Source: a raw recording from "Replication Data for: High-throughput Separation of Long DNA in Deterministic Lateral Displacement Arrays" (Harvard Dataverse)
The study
The authors pump purified, dye-stained DNA of different lengths through PDMS micropillar arrays designed for size sorting (deterministic lateral displacement) and test how length, concentration and flow speed affect its path. There are no cells or enzymes; transport is passive.

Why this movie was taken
It is one of four 100x recordings at single-molecule dilution, at different pressures, made to view individual molecules. Phage T4 DNA (166 kbp, 0.01 µg/mL) is in 5x TE with 3% beta-mercaptoethanol plus Pluronic, at 22 °C. Grey is widefield fluorescence of the intercalating YOYO dye; the pillars are unstained. Pillar pitch is about 18 µm, gaps 2.8 µm, row shift 1/50. Flow runs left to right at 3.5 mbar, mean speed in the gaps about 21 µm/s. Scale is about 0.16 µm/pixel (inferred). The 228 frames, 42.1 ms apart, cover 56.20 to 65.76 s of an 83 s recording, an excerpt chosen for most passing DNA; when flow started is unknown. Exposure was 19 ms; pairs of raw frames were averaged and smoothed, at one fixed contrast (gamma 0.7). Widefield imaging includes out-of-focus light. Records disagree on the position: the file name says "in", the paper says the end of the device.

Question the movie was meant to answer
What shapes do individual long DNA molecules take as they pass the pillars at this flow speed, and how, if at all, do these change with time?

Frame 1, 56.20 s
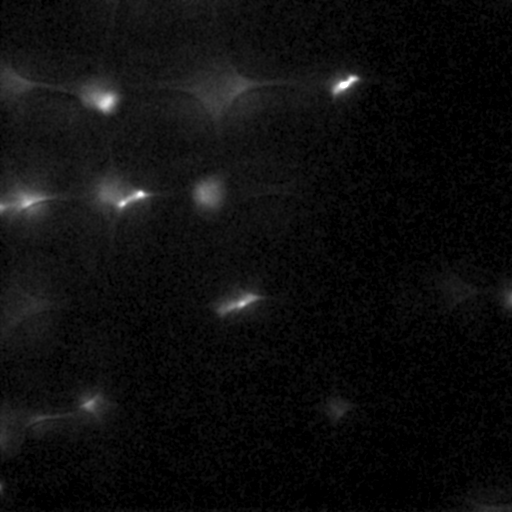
T4 DNA is a long, flexible, charged polymer. Its contour is about 56 µm, somewhat longer with bound YOYO, but at rest thermal motion folds it into a coil a few micrometres across, comparable to the 2.8 µm gaps. Flow accelerates through each gap between pillars and slows in the wider space beyond, so a molecule is alternately stretched and allowed to recoil. T4 relaxation probably takes around a second in this buffer, similar to the travel time between gaps at 21 µm/s, so a coil may not fully recover before the next squeeze. The experiment asks whether shape is fixed or cycles this way, since DLD sorts by effective size.

At this moment the molecules are in mixed states. Several lie as short, tilted rods in or near the spaces between pillars, some with two dense ends joined by a thinner bridge; all are far shorter than their contour, so they are partly extended or folded. Another, at lower left, appears to trail a strand back through a gap. The round, hazy blob is probably a coil out of focus. Faint four-pointed glows trace the pillar walls, probably out-of-focus or scattered light rather than DNA conformation. One frame cannot show motion or whether any molecule is held.

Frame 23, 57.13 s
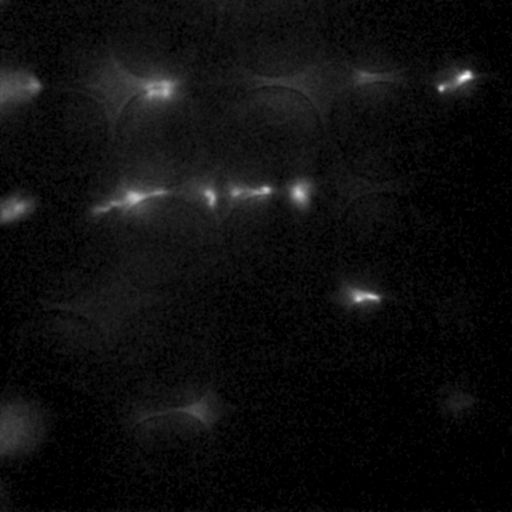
Several T4 molecules go through one stretch-and-recoil cycle per pillar period, so their shape is not fixed. Three in focus, one in each of the upper three lanes, thin and lengthen in or just past a gap, buckle into zigzags or hooks as they leave, collapse to compact clumps in the wide space, then extend again as tilted rods nearing the next gap. Each advances roughly 18–21 µm in 0.93 s, faster through the gap than in the wide space. Probably the leading end slows as flow spreads, so the rear catches up and buckles the chain; flow compression, not relaxation alone, could explain a collapse within a few tenths of a second.

The compact molecule in the top lane advances only about half a pitch, perhaps lingering in slow fluid before a pillar, then opens into a doubled, probably folded, form.

The four-pointed glows also travel downstream, suggesting out-of-focus DNA whose light the pillar walls shape; the lower-left "trailing strand" may be such a glow.

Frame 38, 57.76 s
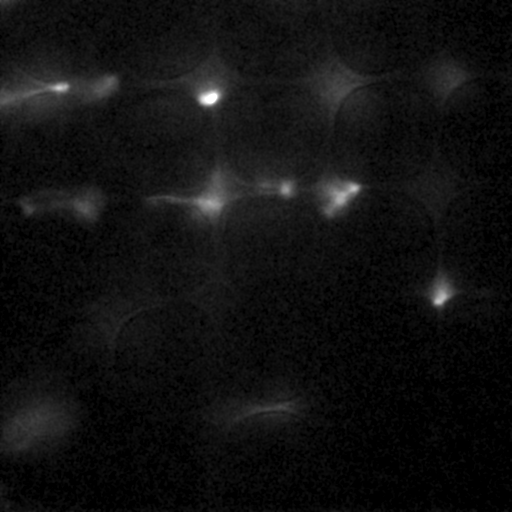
The spreading flow is now visibly piling DNA up from the rear, strengthening the earlier catch-up explanation. In the second lane, a thin strand leaves a gap and runs into a slower clump ahead; by 57.46 s they form one broad, tailed mass, which then points a tip toward the next gap. They could be one molecule's two ends or two overlapping molecules; YOYO labels both alike. Behind it, another chain's front swells in the wide space while its thin tail still threads the gap.

Compaction is quick: the doubled top-lane chain becomes a dense, brighter clump within about 0.3 s, then creeps at roughly 8 µm/s, probably in slow fluid off the lane's midline. The third-lane rod also shortens through a hook. Conversely, the far-right top-lane rod lengthens from about 5–6 to at least 9 µm entering its gap. Neighbouring chains thus show opposite shapes simultaneously, according to position rather than elapsed time.

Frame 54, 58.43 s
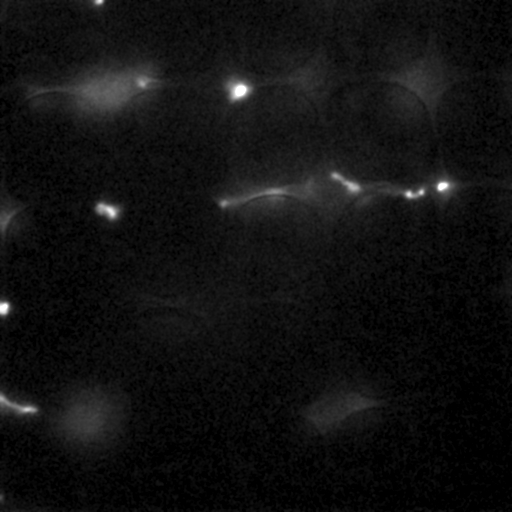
The catch-up mechanism now shows clearly in one T4 chain. In the second lane, the upstream molecule's rear advances about 12 µm while its front gains only about 3 µm, so a faint bridge roughly 14 µm long folds through a zigzag into a brighter 4 µm clump. Elastic recoil could also shorten a chain while the flow carries it along, so the shortening alone does not separate the two. But the ends close at about 13 µm/s, less than the difference the flow itself makes (a compact third-lane clump has just slowed from about 30 µm/s in its gap to 13 µm/s beyond), so flow compression is fast enough without recoil.

Downstream, the opposite happens. The broad mass sends a narrow tip into its gap, draws out behind it, then gathers into a compact leading spot and a separate trailing pair of beads. These could be two molecules parting, or dense regions of one chain joined by DNA too thin to see; breakage is not shown. The chain behind them also extends to about 14 µm through its gap.

The bright top-lane clump stays compact at about 7 µm/s even as it nears the lane's midline, weakening the off-midline explanation. It may lie near the floor or ceiling, where flow is slow.

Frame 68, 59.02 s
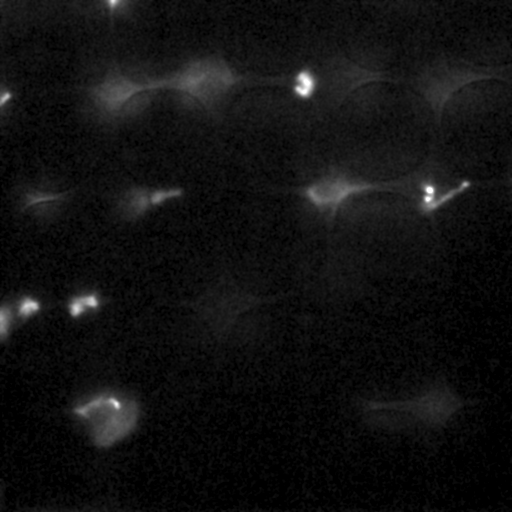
The second-lane T4 DNA now shows two phases at once along what is probably one chain: its rear collapses while its front stretches. The earlier "bead pair" is better read as the front of the rod behind it, since a thin bridge brightens and joins them into an S. The rear then gains about 13 µm and the front 6 µm, so the back packs into two dense spots while the front straightens toward the next gap. The leading spot speeds out of view with no visible bridge, favouring two molecules over one.

Stretching is not obligatory: the top-lane clump crosses its gap compact, averaging about 18 µm/s over the interval and peaking near 29 µm/s in the gap, then opens into a C. Its earlier slowness therefore largely reflected position, weakening the floor-or-ceiling idea.

At lower left, a fast strand catches a slow, hazy coil and hooks over it. They may be two molecules at different depths, or parts of one chain. The upstream second-lane strand blurs into a four-pointed glow, supporting out-of-focus DNA as its source.

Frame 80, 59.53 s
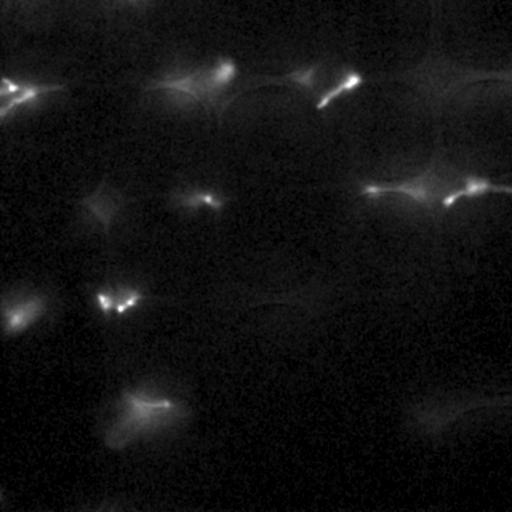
The T4 DNA in the top lane now stretches after crossing the previous gap compact, so passing one gap without stretching does not fix its later response. Its C-shaped clump unfolds steadily into a tilted rod about 8 µm long, front-heavy at the next gap entrance. Converging flow probably pulls the leading part ahead; its starting fold may decide how readily it opens. Behind it, a hazy coil sends a faint tip through the gap; the tip parts from its coil with no clear bridge, then swells as it slows, close to the rod's tail.

The second-lane chain's packed rear is equally transient: one dense spot advances about 8 µm, the other only 3 µm, and the chain reopens while its front leaves view.

In the third lane, a compact clump crosses its gap at roughly 30 µm/s, then slows behind another. Their spacing falls from about 9 to 4 µm as the front clump compacts and reopens. With no clear bridge, they are probably separate molecules, showing that flow alone can close such distances.

At lower left, the hooked strand bunches, then points gapward as the hazy DNA trails. Their shared drawing-out fits either one chain or two overlapping molecules.

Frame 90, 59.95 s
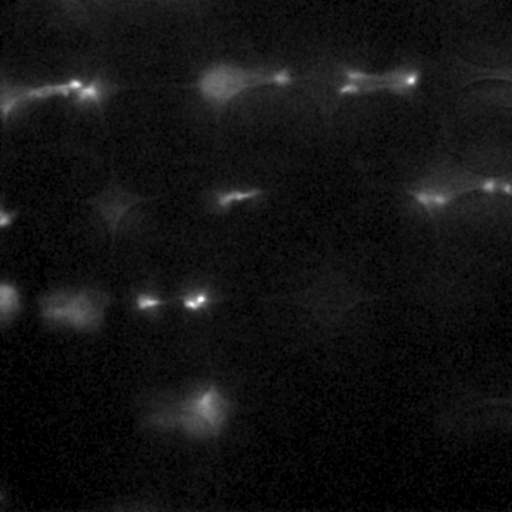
The flow now separates the same two T4 molecules it had brought together, so close approach within a lane is reversible. In the third lane, the front clump crosses its gap first at about 26 µm/s, stretching to roughly 6 µm and shortening to 4 µm as it emerges. The rear one, still approaching, averages about 17 µm/s, so their spacing reopens from 4 to 8 µm. The lack of a bridge supports separate molecules, and flow accelerating through the gap is enough to part them.

The top-lane rod enters its gap as a two-armed form about 12 µm long, narrowed between the pillars. The faint DNA that came through the previous gap behind it has drawn level with its trailing end and sharpened into the second arm. This is therefore probably a second molecule alongside rather than the other arm of one folded chain, though a very thin link could be missed.

Upstream, another chain packs its front into two spots while its tail still threads a gap. The second-lane strand at far right halves to about 5 µm after its gap, whereas the compact second-lane molecule upstream opens toward the next: shape again follows position.

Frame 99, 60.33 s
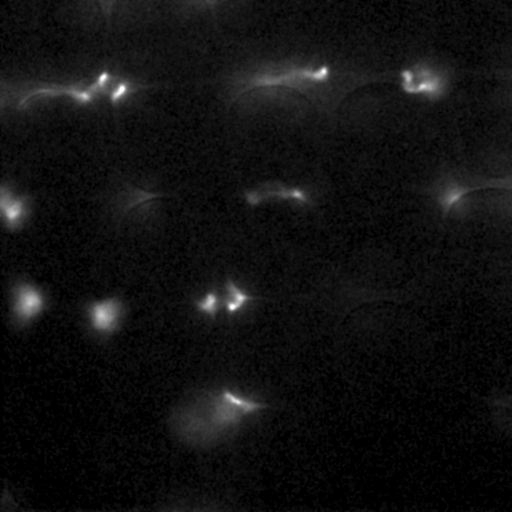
The third-lane pair of T4 molecules closes up again, so their spacing rises and falls with each pillar period. The rear clump crosses the gap at about 26 µm/s while the front one, already in the wide space, averages about 17 µm/s. Their separation drops from about 8 to 5 µm, and the front clump spreads and points toward the next gap. Close approach therefore need not mean attraction.

The two-armed top-lane form contracts from about 12 to 7 µm after its gap, its rear gaining about 10 µm and its front 4 µm. The arms curl together into a ring-like shape, part sharp and part hazy. Because one arm arrived from behind, this is probably two molecules overlapping at slightly different depths, although the ends cannot be followed through the overlap.

Behind it, a hazy mass is drawn out through the gap into a thin, hook-tipped strand, while the second-lane rod lengthens from about 7 to 10 µm. Upstream in the third lane, a broad, out-of-focus coil instead rounds up within about 0.2 s. Extension into gaps and compaction beyond them thus continue side by side.

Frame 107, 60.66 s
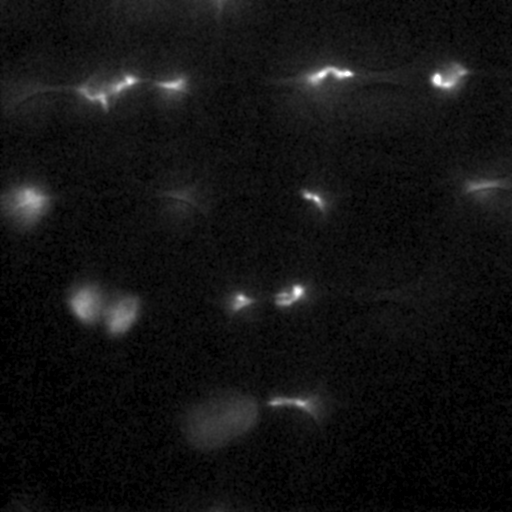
Passage through the gap again parts the third-lane T4 pair, completing another close-and-open cycle. The front molecule draws out through the gap and folds into a hook, averaging about 32 µm/s; the rear one averages 18 µm/s, so their spacing widens from about 5 to 9 µm. While still in the wide space, the rear molecule briefly lengthens across the flow before pointing gapward, probably because spreading fluid compresses it lengthwise and pulls it sideways. Upstream, two hazy coils do the reverse, closing from about 14 to 7 µm as the rear one leaves its gap.

The second-lane rod halves to about 5 µm, its rear gaining 10 µm and its front 4 µm, and the hook-tipped top-lane strand buckles into an arch: both fit catch-up compression.

In the lowest lane, the thin strand pulls clear of the slower hazy coil. With no visible bridge, two molecules at different depths now seem likelier than one chain, though a very thin link could be missed.

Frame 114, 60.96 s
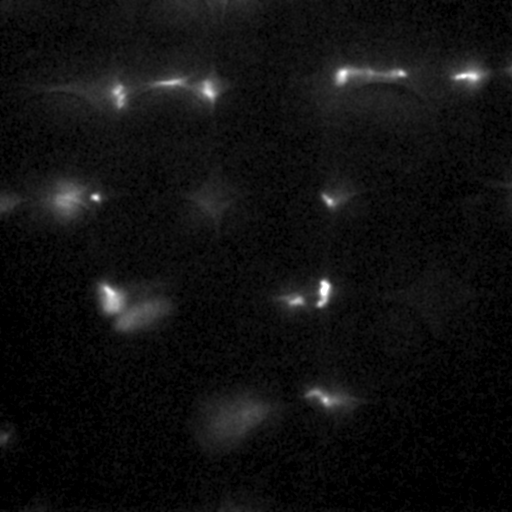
Flow now brings the third-lane T4 pair together a third time. The rear molecule crosses its gap at about 29 µm/s while the front one, in the wide space, averages 19 µm/s, so their spacing falls from about 8 to 5 µm. The front molecule also swings from a hook into a rod about 5 µm long lying across the flow. Its partner did the same in the wide space, which supports lengthwise compression and sideways extension by spreading fluid.

Converging flow does the opposite to the top-lane arch, which straightens from about 8 to 12 µm as its front outruns its rear.

Further right, the hazy part of the ring-like form runs ahead as a leading arm and separates with no clear bridge, leaving the sharp part as a compact clump. This further supports two overlapping molecules, one overtaking the other. Upstream, a zigzag likewise sends a thin strand into its gap, leaving a dense doublet behind.

In the second lane, a sharp spot emerges ahead of a hazy coil and then keeps pace with it: probably an in-focus chain end, or a second molecule.

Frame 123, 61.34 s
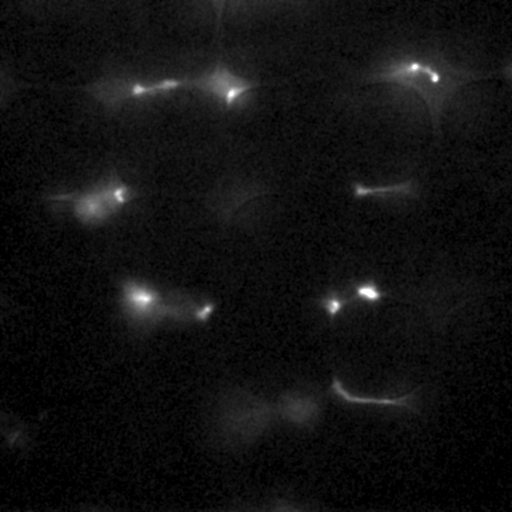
Position in the array is not enough to set a T4 molecule's shape: three chains reach equivalent gap entrances together but open differently. The second-lane chain unfolds from about 6 to 10 µm and the lowest-lane chain from about 9 to 14 µm, their fronts gaining about 10 µm and their rears 4–5. The front molecule of the third-lane pair turns along the flow but stays about 4–5 µm long and bright. Its initial folding or its depth could explain this; in other stretching flows, identical DNA molecules also unfold differently depending on their starting coil ("molecular individualism").

The pair comes closest mid-interval, at about 4 µm, then parts to about 6 µm.

In the top lane, a crosswise doublet turns into a 7–8 µm rod entering its gap, while both strands ahead pack up beyond theirs. In the second lane, a faint strand follows the hazy coil through its gap.

Upstream in the third lane, hazy DNA is drawn through a gap and ends in a sharp spot, so this end probably moved into focus. In the lowest lane, the hazy coil becomes two lobes, perhaps one chain straddling its gap.

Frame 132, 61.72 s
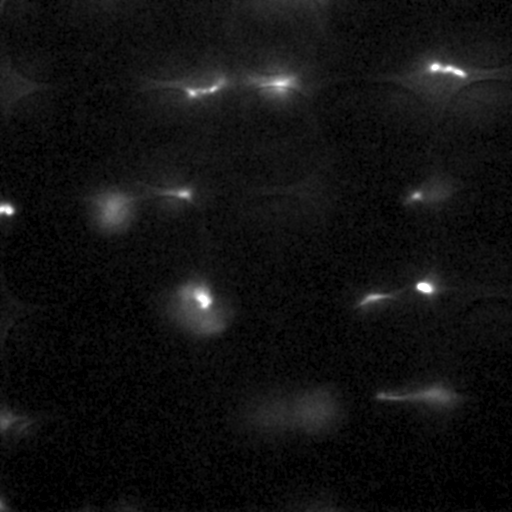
The third-lane T4 pair shows that the same approach to a gap can open one molecule but not the next. The front clump passes through still bright and about 4 µm long, averaging about 25 µm/s, whereas its partner unfolds into a pointed rod about 7 µm long. Starting fold, depth or exact flow path could differ. Their spacing grows again, from about 6 to 9 µm; the faint line between them may be glow from the pillar walls.

Upstream, a mass extends to roughly 6 µm, then shortens as it overtakes nearly stalled DNA in the wide space. They merge into one bright-cored haze, but both were followed in as separate coils about 14 µm apart, so they are probably two overlapping molecules.

In the second lane, the sharp spot stops keeping pace with its coil: it gains about 10 µm against 3–4, and their hazy neck fades. This favours a second molecule, although an invisible link remains possible. The faint strand behind runs into the same coil.

The lowest chain's front now swells beyond its gap while its tail stays straight, consistent with compression starting at the leading end.

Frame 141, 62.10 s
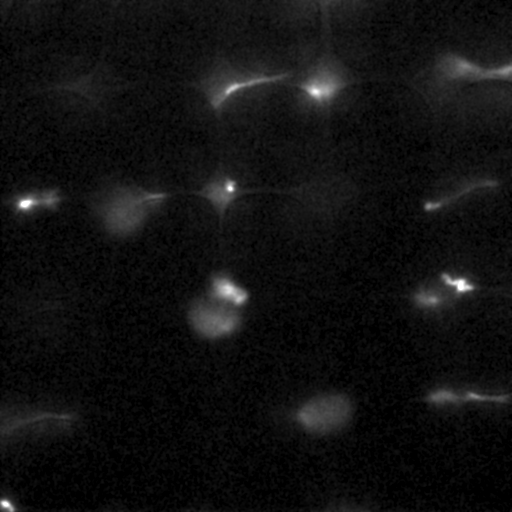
Each T4 molecule again responds to the fluid around it, and in the lowest lane one probable chain does opposite things at once. As its rear leaves the gap it gains about 9 µm and packs into a bead, while the once-swollen front thins toward the next gap. Behind it, the two hazy lobes gather into one oval as the rear gains about 10 µm and the front 2. This supports one chain straddling its gap, though two could overlap.

The second-lane spot loses its tail, briefly lies crosswise in the wide space, then compacts, again fitting lengthwise compression. The coil behind sends its own fine tip gapward, further favouring two molecules.

In the third lane, the merged DNA resolves into a bright clump and a hazy coil beside it, so they are probably two molecules. The pair downstream closes from about 9 to 6 µm; its front clump, compact through the last gap, now opens into a zigzag in the wide space, so opening is not confined to converging flow.

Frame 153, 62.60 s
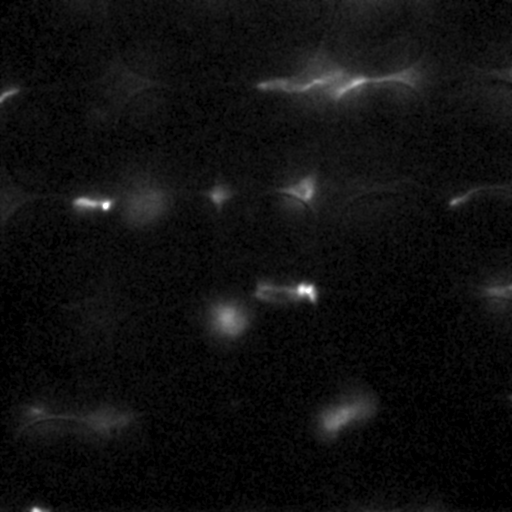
Flow now pulls apart the two overlapping T4 molecules in the third lane, strengthening the two-molecule reading. The clump averages about 19 µm/s and lengthens from about 7 to 10 µm while crossing its gap, but its hazy neighbour gains only about 2 µm and rounds up. The neighbour lies off the lane's midline, probably in slow fluid between pillars. The stretched chain's front has reached the wide space and turns dense and blunt, again fitting compression from the leading end.

In the second lane, the hazy coil's fine tip also parts from it without a visible bridge, gaining about 10 µm against 4. This second spot may be the faint DNA that had run into the coil from behind, so three molecules could have overlapped there; it could also be the coil's own leading part, linked by DNA too thin to see. The first spot draws out through its gap, then spreads into a fan, partly wall glow.

In the top lane, the compact clump unfolds to about 14 µm through its gap as the strand behind overtakes its tail. Their offset ends favour two molecules.

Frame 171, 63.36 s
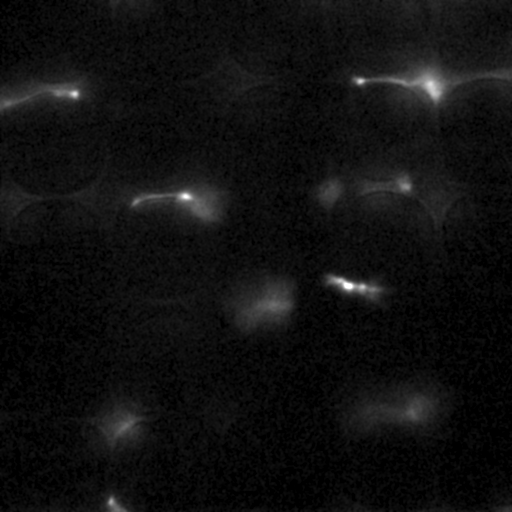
The third-lane T4 DNA completes a whole collapse-and-reopen cycle in 0.76 s. Leaving its gap, the chain shortens from about 10 to 6 µm in 0.25 s, its rear gaining roughly 7 µm and its front 2, and buckles into a zigzag. It then reopens to about 10 µm as its front outruns its rear toward the next gap. Its hazy neighbour falls further behind and drifts toward the lane's midline, spreading gapward; there is still no visible bridge.

In the second lane, a clump draws out to about 10 µm through its gap and its bright front meets the hazy coil slowing ahead. Contact alone does not show linkage: the two spots downstream close from about 14 to 9 µm, then part to 12.

The overlapping top-lane strands now look like one 14–18 µm strand that packs from its front, so their earlier offset ends are weaker evidence for two molecules. The faint glow ahead of it travels on through the next gap, so it is probably out-of-focus DNA, perhaps the other molecule. At the left of this lane, a dim spot creeps at about 5 µm/s beside a pillar, well ahead of the next strand and with no visible link to it.

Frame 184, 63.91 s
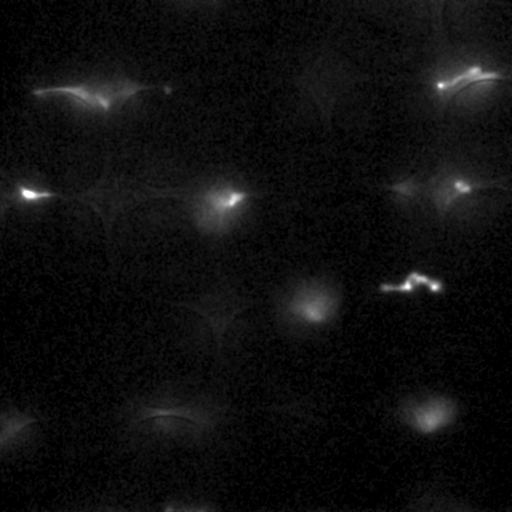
Flow again folds T4 chains just past a gap while opening them toward the next. In the third lane, the chain straightens to about 12 µm through its gap, then its front buckles into an arch in the wide space while its rear stays straight, leaving its ends about 10 µm apart. Seeing the bend begin at the front supports compression from the leading end.

In the second lane, the clump with a tail packs from about 10 to 4 µm within 0.3 s, and its bright spot passes through the hazy coil and points toward the next gap. The coil gains only about 2 µm, so these are probably two molecules at different depths.

The right-hand top-lane strand folds from about 13 to 7 µm, then reopens to about 10. At the left, another packs its front in the wide space while hazy DNA begins to point toward the next gap. The dim spot ahead of it leaves the pillar's side, sharpens and speeds up to about 25 µm/s as it enters the gap. It was already there before the strand arrived, so it is probably a separate small piece of DNA or dyed speck rather than a tip sent out by this chain.

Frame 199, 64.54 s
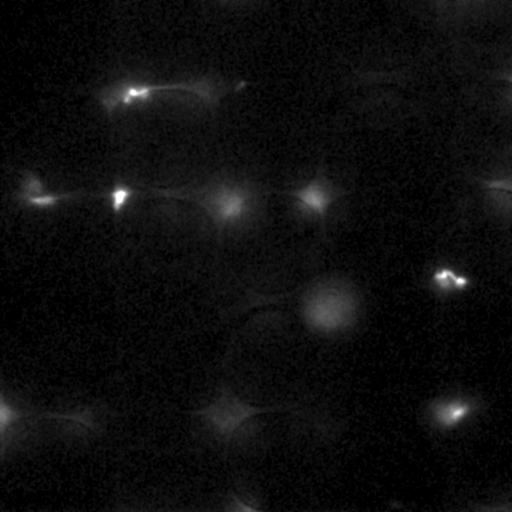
Flow now separates the second-lane bright strand from the hazy coil it had overlapped, confirming that contact there did not link them visibly. The strand thins through its gap, then gathers into a hazy, four-pointed mass in the wide space. It gains about 13 µm against the coil's 2 µm, with no clear bridge, so two T4 molecules remains the better reading. Behind them, a bright clump crosses its gap without much stretching at about 24 µm/s, then turns crosswise, again fitting lengthwise compression.

The third-lane chain finishes packing within 0.3 s: its rear gains about 6–7 µm and its front 1 µm, halving it to about 5 µm. It then creeps at about 8 µm/s while its fold loosens slightly, so it has not yet reopened.

Two slow coils further back change differently: the third-lane one blurs into an even disc, while the lowest-lane one passes through a two-lobed form to a sharper, forward-pointing core. Probably their DNA shifts in depth as well as shape.

In the top lane, the rear packs tightly while hazy DNA ahead of it moves on through the gap, its light arching along the pillar. The small spot further on advances about 12 µm and stays apart from it.

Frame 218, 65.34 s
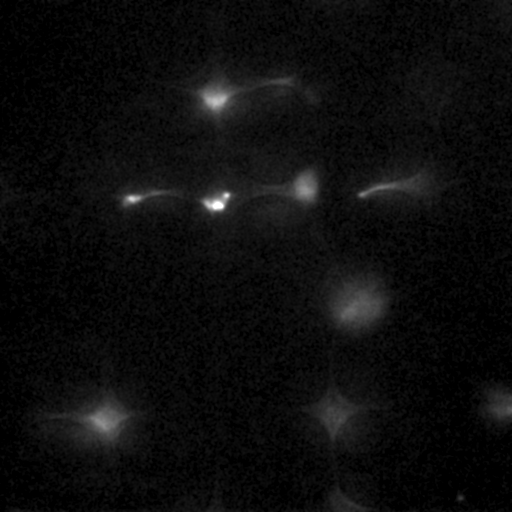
Second-lane T4 DNA now runs through the whole cycle along the lane. The bright strand that had blurred into a four-pointed mass reopens within about 0.5 s into a strand about 12 µm long, spanning the next gap. Behind it, the hazy coil creeps at about 6 µm/s, then averages 20 µm/s through its gap and emerges broad across the flow, consistent with lengthwise compression. The bright clump crosses only modestly stretched (about 5–6 µm) and repacks, while the hindmost molecule gathers in the wide space, then sends a thin tip gapward, its front gaining about 7 µm and its rear 3.

The third-lane chain reopens to about 8 µm before leaving view, so its creep was a pause.

In the lowest lane, two hazy glows each advance about one pitch, arching at gaps and becoming four-pointed again between them: moving DNA probably supplies the light and the pillars its outline.

In the top lane, the packed chain sends a tip toward the spot ahead, narrowing the distance from about 7 to 3 µm, but linkage remains unproven.

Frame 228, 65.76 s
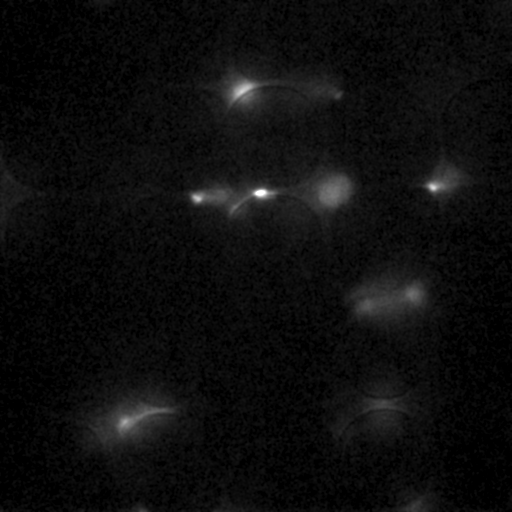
The second-lane T4 DNA again shows opposite shape changes by position. The leading strand packs from about 12 to 6–7 µm beyond its gap as its rear gains roughly 11 µm and its front 5, repeating catch-up compression. Behind it, the hazy coil rounds up in the wide space, while the bright clump opens from about 5 to 9 µm entering its gap. Its trailing arm follows the pillar's curve, so it may be DNA along the wall or partly wall glow.

Two slow, hazy coils now open as well. The third-lane disc resolves into two lobes about 8 µm apart, and the left lowest-lane glow sharpens into a core with a forward tip, supporting DNA as its source, probably with a change in depth.

In the top lane, the tip's haze reaches the spot ahead; catch-up alone could explain this, so linkage stays unproven.

Overall, these chains cycle by position, with individual variation, and show no steady drift toward one shape.

